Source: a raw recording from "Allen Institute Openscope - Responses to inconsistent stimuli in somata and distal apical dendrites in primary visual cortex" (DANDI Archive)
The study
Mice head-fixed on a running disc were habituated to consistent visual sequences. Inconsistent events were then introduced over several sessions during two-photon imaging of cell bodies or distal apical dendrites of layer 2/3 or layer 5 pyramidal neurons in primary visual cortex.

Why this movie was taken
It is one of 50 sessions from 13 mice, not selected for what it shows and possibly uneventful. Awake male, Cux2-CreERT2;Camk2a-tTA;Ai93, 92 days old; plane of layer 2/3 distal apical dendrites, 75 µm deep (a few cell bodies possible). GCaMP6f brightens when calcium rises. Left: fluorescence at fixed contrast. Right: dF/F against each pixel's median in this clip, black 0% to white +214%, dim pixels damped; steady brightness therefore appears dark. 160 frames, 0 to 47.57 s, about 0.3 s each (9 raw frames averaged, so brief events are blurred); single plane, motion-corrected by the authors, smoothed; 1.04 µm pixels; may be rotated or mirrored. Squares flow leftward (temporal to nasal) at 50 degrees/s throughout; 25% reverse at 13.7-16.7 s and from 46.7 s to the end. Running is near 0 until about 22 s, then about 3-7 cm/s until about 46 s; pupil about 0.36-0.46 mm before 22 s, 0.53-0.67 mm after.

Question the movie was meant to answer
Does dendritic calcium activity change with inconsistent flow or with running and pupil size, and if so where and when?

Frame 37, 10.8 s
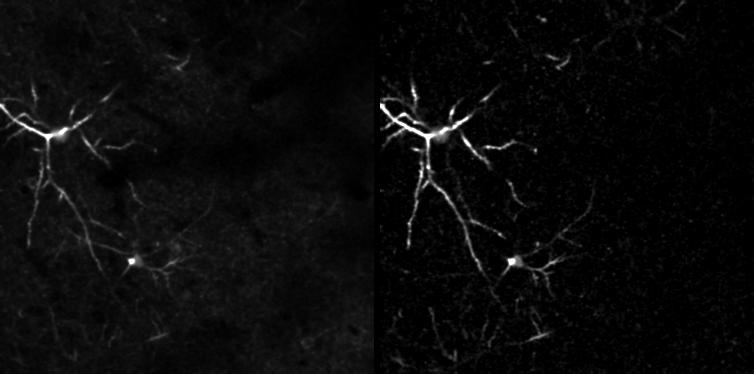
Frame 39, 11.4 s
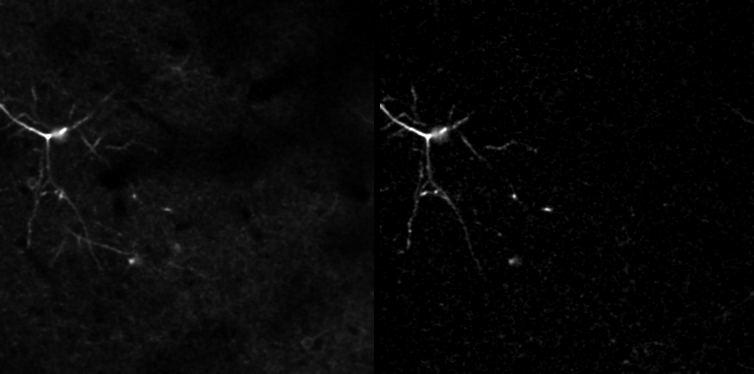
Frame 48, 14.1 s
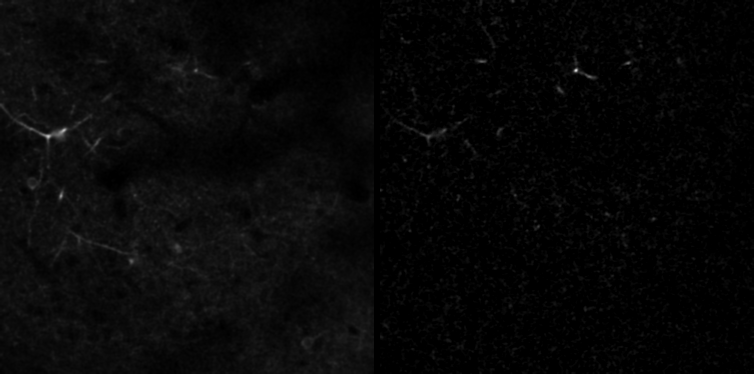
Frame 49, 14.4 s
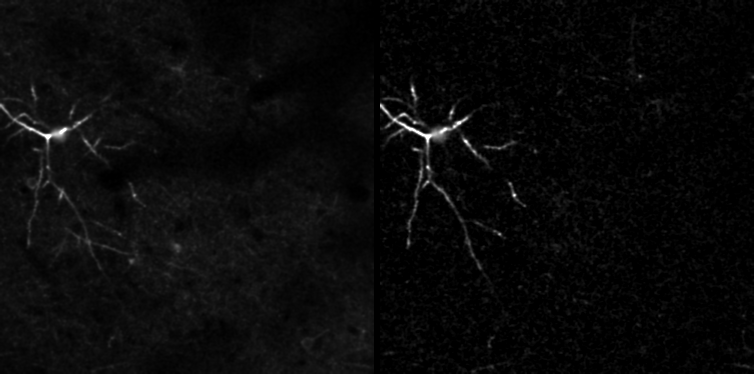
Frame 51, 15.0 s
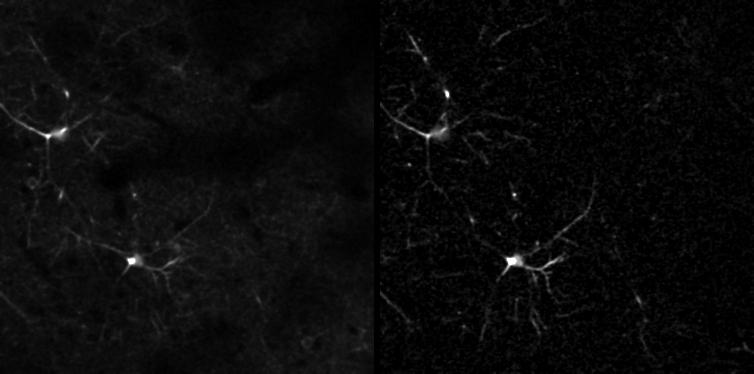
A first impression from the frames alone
A hotspot on a forked-neuron segment appears in one tuft-wide event but not in the others. At 11.4 s a bright spot lights at this site while the forked tuft is fading. At 14.4 and 14.7 s the curved segment there rises with the forked neuron and the same spot is its brightest point. At 15.0 s the spot outlasts the segment. In the forked events at 10.8, 22.1, 45.2 and 47.6 s the segment rises smoothly without the hotspot. This could be a local input zone or a cluster of active spines adding calcium to the global event, here during the violation, or another neuron's process crossing the same point. The notes treated the 11.4 s spot as a foreign process and did not link it to the later event.

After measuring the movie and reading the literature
One flashing dendrite spot is two sources
A bright calcium spot on a nerve-cell branch in mouse visual cortex is real, but its flashes appear to come from two sources about one micrometre apart: a point on this cell's branch that was unusually bright in one of the cell's six activity bursts, and a second source that flashed together with a distant spot on four occasions and may belong to another cell.

What cannot be done comes first: there is no z-stack and no raw 30 Hz movie here, so neither source can be traced to a cell, and onset order within 0.3 s is unknown.

The forked layer 2/3 neuron lights up as a whole six times. A point on its curved branch is strongly brighter than the flanks predict in one of the six, at 14.4-15.3 s (12-20 SD; ratio 4.6 against 1.5-1.9 in the other five). Across 594 px of the neuron's traced arbor no other place doubles its own usual ratio in any event. It is not strictly unique: a weak excess appears at 22.7-23.0 s.

The flash at 11.4 s, which the reader linked to it, seems to be a different source. The same small area also flashes at 17.9 s and about 42-43 s, with the segment silent. In all 6 such frames (4 bouts) a second point about 36 µm away flashes too; it does so in 0 of 7 frames of the other kind. The partnered flashes lie about 1 px further along the axis, in 3 of 3 groups. Against this: tested by bout the shift gives P = 0.067; the correlation falls to 0.28 without the two strongest flashes; the shift is along the branch, not off it; and at 11.4 s two more points flash on or beside the arbor and never again with the partner.

The 14.4 s source fits the forked neuron best (0.7). A small bump at its exact place rises in all five other events of this neuron, and a chance punctum on a segment-shaped strip at that moment occurred in 2 of 2376 off-arbor placements. The partnered source is probably another process, perhaps an axon with two varicosities (0.75). Identity, synaptic input and cause are inferred. One event inside an inconsistent-flow epoch, with none in the second epoch's forked event, supports no stimulus link.

Processing: averaging 9 frames and 0.9 px smoothing blur kinetics and make both points near-resolution blobs; the display is 8-bit, unsaturated here. They could shade the 1 px offset but not create a 50-grey excess on one site. The excerpt is 47.6 s of a session of about 70 minutes, so 'one of six' may not hold over the session. Claims are for this site in this movie only; the other movies could not test it.

Nearest print is PMC6821494: local spine and persistent branch activity, and the warning about crossing boutons. The dataset papers do not report this event in the passages read. What remains new is a single example. Raw frames over the whole session and a z-stack would decide.

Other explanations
1) One local zone on the forked dendrite makes both the 11.4 and 14.4 s flashes (the first reader's link). For: within about 1 px; both near forked activity. Against: partner in 6 of 6 versus 0 of 7 frames; position groups do not overlap. About 0.1.
2) A foreign, B the forked neuron's own: favoured, about 0.55.
3) Both foreign. For: independent puncta are common here. Against: B sits on the neuron's own bump and starts with it; chance strips 2 of 2376. About 0.2.
4) A and B are two neighbouring spines of the forked neuron, the partner a further spine or another cell's. For: A lies on the axis. Against: a faint line that rises in forked events passes about 8 px from the partner (y 201 at x 167), and the partner does not rise in 10 forked frames (-3.4 to +2.2). About 0.1.
5) Motion, focus, saturation, averaging or scaling. Against: shifts at most 0.22 px, no saturation, same in the fluorescence panel. Below 0.03 for the hotspot; somewhat higher for the 1 px offset.
6) Inconsistent flow. One strong event inside an epoch; the forked event of the second epoch (frames 159-160) has ratio 1.48. Not supported, n = 1.

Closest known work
Nearest: PMC6821494 (opened, passages), motor cortex L2/3 and L5 dendrites with spines. Same: most dendritic transients coincide with global events, spines can be active independently, branch activity can persist after multi-branch events; crossing axons and boutons would otherwise appear as strongly independent dendrite or spine activity. Differs: 3D structure, soma reference, motor cortex. Left as new: only this one example in V1 L2/3, of an extra local signal in 1 of 6 events with a second source about 1 µm away.
PMC6664352 (opened, passages): review; synaptic spine calcium stays local, back-propagating spikes fill shaft and spines, boutons have their own transients. No such crossing case seen.
PMC10192216 (opened, passages): same dataset; intersecting dendrites, no sub-segment event.
PMC6974354 (abstract only): V1 layer 5 tufts with widespread correlated transients.
PMC8979587 (abstract only): branch-specific calcium in L2/3 cells; branch scale.

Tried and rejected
First residual scan (75 detections, mostly soma and branch points): local scaling failed there; replaced by the per-site ratio test, which excludes the soma area. Round-puncta count (520 positive, 97 negative detections in the main movie): not clean; my earlier density arithmetic is dropped for the strip test. Regression for sites with B's time course: besides the spot only a patch at (33,91), which rises in all forked events. Second cell body as B: silent in frame 49. The other off-neuron sites I sampled start in frame 50, but they were hand-picked. Two forked-arbor sites correlate with the partner at r = 0.65 and 0.64, due to frame 39 alone (0.03 and 0.13 without it). My 'line beside the partner' mask in a check missed the faint line; a check located it. Circular shifts: 0 of 154 reach the observed covariance, but it rests on few bouts. Landmark fit failed in frame 49. Frame 116: another dendrite lies beside the segment, spot at baseline.

